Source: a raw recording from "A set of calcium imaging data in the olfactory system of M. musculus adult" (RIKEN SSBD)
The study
The authors use in vivo two-photon GCaMP imaging of sensory neuron cell bodies, their axon terminals in glomeruli, and mitral/tufted cells, comparing activity during nasal airflow (natural breathing, artificial sniffing or continuous flow) and during odors at several dilutions.

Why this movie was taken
It is one of a series on benzaldehyde and ethyl hexanoate mixtures under periodic or continuous airflow. Here the label indicates 'BZehx' at 1:10000 (proportions unknown) with periodic airflow, one artificial sniff per 0.6 s (inferred). The signal is from mitral/tufted cells, inferred to be dendrites in glomeruli; GCaMP variant not recorded. Both panels show the same 509 x 24 µm strip, 0.66 µm per pixel. Top: gray fluorescence, fixed contrast, lightly smoothed. Bottom: dF/F against the mean of 41-46 s, blurred by 4 µm: black no change, red +30%, yellow +80%, white +150% or more, blue -25%, cyan -50%. The 188 frames, 0.106 s apart (each a mean of 3 scans), cover 41.0-60.8 s of a 315 s recording. Stimulus times are not recorded; first odor onset (of six) at about 48 s is inferred from other sampled trials. There is no breathing trace, and no motion or bleaching correction. The recording was not chosen for its content and may be uneventful.

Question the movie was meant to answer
Does fluorescence change along the strip around the inferred odor time or with the sniff cycle, and if so where, when and in which direction?

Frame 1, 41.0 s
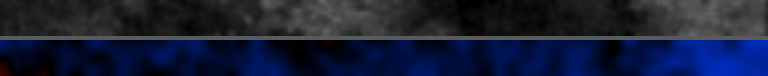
Mitral and tufted cells, the output neurons of the olfactory bulb, each send an apical dendrite into a single glomerulus, where sensory axons expressing one receptor type release glutamate onto it. Dendritic depolarisation and spikes let calcium in, and GCaMP reports that calcium. Periglomerular and short-axon cells add inhibition, so an odor can lower as well as raise a glomerulus's output. Airflow alone can matter too: in other work, olfactory sensory neurons respond to mechanical pressure, and mitral/tufted calcium locks to the sniff rhythm without odor [PMC7378796]. Here artificial sniffs probably arrive every 0.6 s, and the experiment asks what a dilute benzaldehyde-ethyl hexanoate mixture adds to that rhythm.

Two patches of brighter neuropil, one mid-strip and about 90 µm across, the other at least 70 µm across and cut off by an end of the strip, are about the size of adult mouse glomeruli (median near 78 µm [PMC12686850]) and are probably dendritic tufts; dimmer tissue separates them. Before the inferred odor, calcium is slightly below its 41-46 s average along most of the strip and lowest in the end patch, by roughly 15%. That patch may be between sniff-driven calcium rises, but one frame cannot separate this from slow drift or tissue movement.

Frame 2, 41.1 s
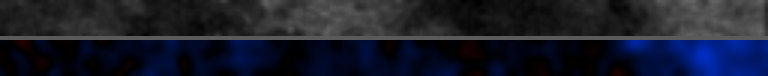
The end glomerulus stays in its low-calcium state, still a little over 10% below its 41-46 s average, while the rest of the strip sits closer to its own average. Seeing the deficit twice makes single-frame noise an unlikely cause. It does not show a sniff trough, though: 0.1 s is only about a sixth of the presumed sniff cycle, and GCaMP signals often take a few hundred milliseconds to decay, so a low level would be expected to persist this long whatever caused it.

The slight recovery elsewhere is largest in the dim tissue between the two patches, from about 6% to 1% below average, with no focus on the mid-strip tuft. That tissue may hold dendrites of its own that are driven a little earlier than the end glomerulus, but a change this small in one frame could equally be noise. No glomerulus has clearly been activated.

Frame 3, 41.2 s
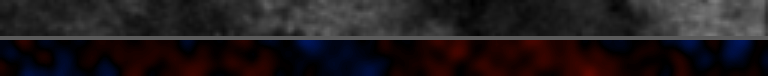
Calcium in the end glomerulus climbs back to about its 41-46 s average within one frame, erasing nearly all of a deficit of a little over 10%. That is too abrupt for bleaching or slow drift, which leaves a rapid calcium rise or tissue movement. A fast rise is plausible: a sniff can drive sensory axons to release glutamate together, and fast GCaMPs can brighten within about 0.1 s even though they decay more slowly. So the earlier low level now looks more like a possible sniff trough.

The rest of the strip argues for caution. The dim tissue between the tufts also goes slightly above average, while part of the mid-strip tuft stays slightly below. Glomeruli could differ in their sniff drive or phase, but a shift in depth from heartbeat or breathing could also change both tissues. A rise in the end glomerulus repeating about every 0.6 s would favour sniff coupling, though breathing movement could share that rhythm.

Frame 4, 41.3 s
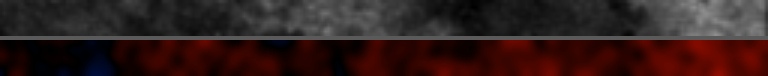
Calcium in the end glomerulus keeps rising, passing its 41-46 s average to roughly 12% above it. Together with the previous step, that is a swing of about 25 percentage points in 0.2 s, spread across the whole tuft. Such a continued climb fits a synchronous burst of sensory input depolarising mitral/tufted dendrites, with GCaMP still catching up, and strengthens the case that the earlier low was a sniff trough. If so, airflow alone is driving this glomerulus, well before the inferred odor.

The rise is strongest there but not confined to it. The dim tissue between the tufts and part of the mid-strip tuft are also modestly above average, while the far end stays near average. Several glomeruli may share the drive, with dendrites or out-of-focus light carrying it between them. The tuft's fine detail stays in place to within about half a micrometre, so sideways movement cannot produce the swing; a depth change could still brighten much of the strip.

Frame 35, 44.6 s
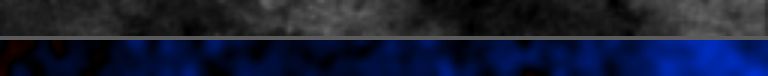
The end glomerulus is back in a low-calcium state, roughly 15% below its 41-46 s average and close to its level at 41.0-41.1 s, so it has probably been swinging around a stable level rather than activating lastingly. Just before this it stood about 17% above average, then fell through average to the trough in about 0.2 s. This return of the low state supports a sniff-coupled cycle: sensory axons release glutamate in a burst, then release wanes while mitral/tufted dendrites clear calcium, perhaps helped by periglomerular inhibition. The two troughs are about 3.6 s apart, six cycles of 0.6 s, and peaks have recurred at about that spacing in between.

The fall is about as fast as the earlier rise, which is quick for GCaMP decay, and the dim tissue and mid-strip tuft dip weakly too. Depth movement may therefore contribute, although the end tuft dims most, with its border and fine detail in place.

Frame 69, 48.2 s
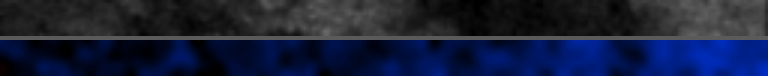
The end glomerulus is still alternating around the same level, with no lasting odor response at about the inferred onset. It is again roughly 15% below its 41-46 s average, as at 44.6 s, after standing about 15-17% above average 0.2-0.3 s earlier. The similar swing suggests that the same rhythmic drive, probably airflow-locked sensory input, persists; its peaks have varied between about 11% and 25% above average. If odor has just entered, receptor transduction and synaptic drive may need longer to show, so this cannot be called a non-response.

The dim tissue between the tufts began falling first, dropping below average while the end glomerulus was still high. This weakens my earlier suggestion that light or dendrites from that glomerulus carry the signal there. The two regions may differ in sniff phase or inhibition, but tissue movement in depth could also affect them differently. The between-tuft dip, about 10%, looks slightly deeper than at 44.6 s, too little to call odor-evoked inhibition.

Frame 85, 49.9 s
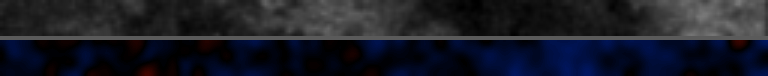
The end glomerulus goes through another brief calcium rise within the range seen before the inferred odor, so nearly 2 s after that onset there is still no clear odor response. Its dendrites climb from about average to roughly 13% above it, hold for about 0.2 s, then drop to slightly below average within one frame. Rises like this have come every 0.6 s, which fits airflow-locked input but does not establish it.

The dim tissue between the tufts again leads: it is already above average while the end glomerulus is still near it, and it falls first. This repeated order, worth about 60 ms on average over the cycles so far, suggests a real phase difference, perhaps from earlier sensory drive, stronger inhibition or a different mix of mitral and tufted dendrites, which lock to the sniff at different times in other work [PMC7378796]. Calcium bound to GCaMP usually declines more slowly than this drop, so movement in depth may add to it, but the tuft's fine detail does not move sideways with the rhythm. The mid-strip tuft changes only weakly, with no sustained rise or suppression.

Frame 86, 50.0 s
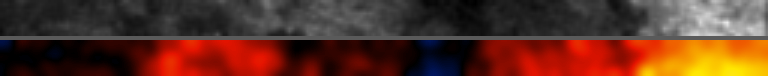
The mitral/tufted dendrites of the end glomerulus now show a calcium rise well beyond their earlier swings, and this is the first good candidate for an odor response. They go from slightly below average to roughly 60% above it within 0.1 s, up to nearly 80% in places, against peaks of at most 25% before. The likely cause is odor reaching the epithelium, so that many sensory axons release glutamate together. The delay of about 2 s from the inferred onset could be delivery time or an error in that estimate.

The rise is uneven. The tissue beside the end glomerulus and a separate, glomerulus-sized patch beyond the mid-strip tuft each rise to about 25% above average, while the mid-strip tuft is only about 7% up and a narrow zone next to it stays at or just below average. Such a pattern fits receptor-specific input, differing in strength or in timing, better than a general brightness change. The dim tissue I treated as a separator therefore probably contains responsive dendrites of its own. One frame cannot show whether the quiet regions are unresponsive or late, or whether the rise lasts.

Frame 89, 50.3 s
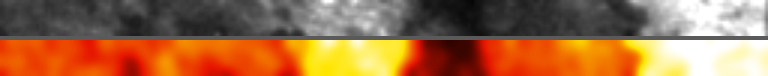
The mixture, or whatever this stimulus delivered, now drives mitral/tufted dendrites along nearly the whole strip, but at different times. The end glomerulus reaches about 150% above its 41-46 s average by 50.1-50.2 s, in part beyond the display limit, and eases slightly by 50.3 s. The tissue beside it and the patch beyond the mid-strip tuft level off near 50%. The mid-strip tuft starts about 0.1 s later and climbs to roughly 95%, so its quiet at 50.0 s was lateness rather than lack of response. The far end is slower still, reaching about 40%.

Staggered timing fits receptors of differing sensitivity, with weaker inputs reaching threshold later as odor builds up; local excitation and inhibition may also shape it. In other work, onset latencies of glomerular interneurons differ between glomeruli over about 150 ms [PMC6397951], so a lag of 0.1 s is within the usual range. Tuft borders stay in place, and the narrow zone beside the mid-strip tuft rises only about 10%, so movement or scattered light cannot explain most of this. Whether it outlasts the sniff is still open.

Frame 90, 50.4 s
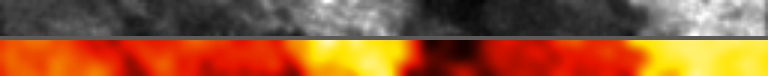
The first responders are already losing calcium, and the later ones are only starting to or still hold, so this burst is ebbing in roughly the order it began. The end glomerulus falls from about 140% above its 41-46 s average to about 95%, the tissue beside it from about 50% to 30%, and the patch beyond the mid-strip tuft from about 45% to 35%. The mid-strip tuft has only just passed its maximum, easing from about 95% to 80-85%, and the far end holds near 40%. Glutamate release has probably waned first where input arrived first, perhaps with periglomerular inhibition hastening the fall, while later glomeruli are still driven.

The end glomerulus loses about a fifth of its total fluorescence in 0.1 s, proportionally similar to its rapid pre-odor falls. The same airflow rhythm could therefore cause much of this drop, and it need not mean the odor drive is ending. Calcium remains far above the pre-odor peaks. A renewed rise around 50.6 s would fit sniff-by-sniff odor drive, though pulsed odor delivery could do the same.

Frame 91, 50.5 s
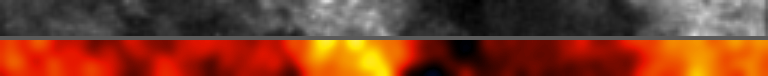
Calcium is now falling along nearly the whole strip, as glutamate release in this burst probably wanes even in the later-responding glomeruli. The far end has joined the decline last, from about 40% to 30% above its 41-46 s average, two frames after the end glomerulus began to drop and one after the mid-strip tuft. The mid-strip tuft slips from about 83% to 63%, the end glomerulus further, to about 50%, and the tissue beside it from about 30% to 15%. The patch beyond the mid-strip tuft also goes down, from about 35% to under 25%.

The narrow zone beside the mid-strip tuft loses much of its small excess, down to about 5%. Because even this weakly driven tissue dims, part of the loss is probably shared, from a common sniff trough or depth movement. The end glomerulus loses proportionally more, and both tufts remain well above average, so the response is ebbing rather than over.

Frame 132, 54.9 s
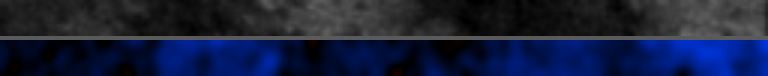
The excitation of the mitral/tufted dendrites has come and gone in two bursts, and by now calcium has settled at or below its 41-46 s average along most of the strip. After the ebb at 50.5 s the end glomerulus surged again to about 140% at 50.7-50.85 s, and the tissue beside it and the patch beyond the mid-strip tuft also repeated their first rise. The mid-strip tuft recovered only to about 47%, half its first peak, and the far end had no clear second rise. Odor drive may have weakened for some inputs, or some glomeruli adapt faster; in other work, repeated odor inhalations can bring adapting glutamate release onto these dendrites [PMC8059884].

From about 51.5 s the end glomerulus fell to roughly 20% below average and stayed below until about 53.3 s. It now cycles again, near average at 54.6-54.7 s and about 15% below here, with the tissue beside it bottoming out 0.1 s earlier, so its phase lead survives the response. That tissue and the patch beyond the mid-strip tuft have stayed low since about 51.7 s, the patch by 5-10% even at its cycle peaks, while the mid-strip tuft and far end are back near average. The loss is thus confined to regions that responded early, unlike uniform bleaching. Reduced sensory release is a likely cause, because suppressed mitral/tufted calcium nearly always came with suppressed glutamate in other work [PMC8059884]; local inhibition is also possible.

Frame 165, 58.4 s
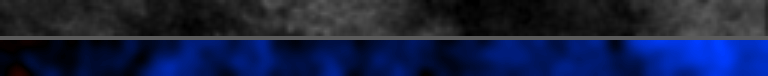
The strip has stayed in its post-odor state, with the rhythm running in the mitral/tufted dendrites but from a lowered level, and with no renewed mixture response. The end glomerulus reaches only about 3% above its 41-46 s average at 58.2 s, then falls to about 20% below by now, deeper than its pre-odor troughs of about 15%. Averaged over its cycles since 53.3 s it sits 8-9% low. Peaks since then have stayed at or below 6%, against 8-25% before the odor, so the swing is smaller as well as lower, possibly from residual adaptation or inhibition.

The tissue between the tufts again starts down while the end glomerulus is still near its peak, so the phase lead persists. The patch beyond the mid-strip tuft comes within 1-3% of average at 58.0-58.2 s before dipping again, closer than at its 54.9 s cycle, so its low calcium is slowly lifting, which argues against steady bleaching. The fall of over 20% in 0.2 s remains quick for GCaMP decay, so movement in depth may still contribute.

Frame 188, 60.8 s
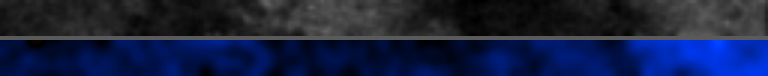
The mitral/tufted dendrites end the clip still cycling but below their pre-odor calcium level in the end glomerulus, with no second mixture response since the double burst. The end glomerulus peaks about 5% above its 41-46 s average at 60.5 s, then falls to roughly 20% below by now. This trough comes 2.4 s after the one at 58.4 s, four cycles of 0.6 s, with troughs in between at that spacing. Both its peaks and its troughs are lower than before the odor, and its cycle average remains about 6-9% down. The mid-strip tuft and far end are within about 2% of their average level over the cycle, so a general loss such as uniform bleaching is unlikely; residual adaptation, reduced sensory release or inhibition could hold this glomerulus down.

This fall takes about 0.3 s, a little more gradual than the last and easier to reconcile with waning glutamate release and calcium clearance. The mid-strip tuft also swings weakly, from about 7% above to 5% below average, so some shared drive or depth movement remains possible. The between-tuft tissue drops below average while the end glomerulus is still slightly above, so its phase lead holds to the end.

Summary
Mitral and tufted cells receive glutamate from receptor-specific sensory axons on dendritic tufts in glomeruli, while local interneurons restrain them. From 41.0 to 49.9 s, the end glomerulus cycled every 0.60 s, from about 15% below to 8-25% above its 41-46 s calcium average. Airflow probably drives this rhythm: in a recording of the same strip under continuous airflow, it shrank to about an eighth. The tissue did not move sideways with it; depth movement from the air pulses remains possible.

At 50.0 s calcium jumped beyond all earlier peaks, probably as the mixture arrived. The end glomerulus reached about 150% at 50.1-50.2 s; the mid-strip tuft and far end followed. The ebb at 50.5 s was a trough between two bursts. The end glomerulus surged again, to about 140% at 50.7-50.85 s, while the mid-strip tuft regained only half its first peak. The end glomerulus fell below average by about 51.4 s.

Its calcium stayed low until about 53.3 s, still rippling, and then cycled at a level 6-9% lower than before, with weaker peaks and deeper troughs. This suggests adaptation, reduced sensory release or inhibition outlasting excitation. No second large response followed by 60.8 s.

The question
Yes, with the causes partly open. Fluorescence changes with both a sniff-like rhythm and a probable odor response. The end glomerulus alternates every 0.6 s before and after the response (low at 41.0 and 60.8 s, high at 41.3 s); the tissue between the tufts follows the same rhythm about 60-75 ms earlier. Its near absence under continuous flow ties the rhythm to pulsed air, not to breathing movement.

A large increase begins at 50.0 s, about 2 s after the inferred onset, in the end glomerulus, adjacent tissue and a patch beyond the mid-strip tuft. The mid-strip tuft follows about 0.1 s later, still high at 50.5 s, while a narrow zone beside it barely responds. The direction reverses to a decrease from about 51.4 s in the end glomerulus and soon after in the adjacent tissue and the patch, but hardly in the mid-strip tuft or far end. Odor attribution remains inferred; two companion recordings show the same response starting at 48.7 and about 49.0 s, so onset time is loose.

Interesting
1. The end glomerulus responds in two bursts about 0.6 s apart, then falls below average. Sniffs may gate odor delivery, but the continuous-flow recording also shows two bursts about 0.64 s apart, so sniff gating is not needed; a pulsed odor or circuit dynamics could set them. Confidence: high in the pattern, low in the cause. Test: record odor concentration and airflow together, and vary odor pulse length under continuous flow.

2. After the odor, calcium stays low in the end glomerulus, adjacent tissue and the patch, and the end glomerulus's airflow rhythm shrinks by about a third. The lowering recurs in both companion recordings, right after each response, so it is not simple bleaching or drift. The odor may leave these inputs less sensitive to airflow; in other work, suppressed mitral/tufted calcium usually came with suppressed glutamate release [PMC8059884]. Confidence: moderate to high for the decrease, low for the cause. Test: image glutamate or sensory terminals, and block GABA receptors locally.

3. Glomerulus-sized regions start and ebb at different times, with the mid-strip tuft peaking about 0.1 s late and the far end later still. Companion recordings show the same order of peaks. Timing might encode mixture components or receptor sensitivity. Confidence: high for the order, low for its meaning. Test: present each component alone over several dilutions, with faster imaging.

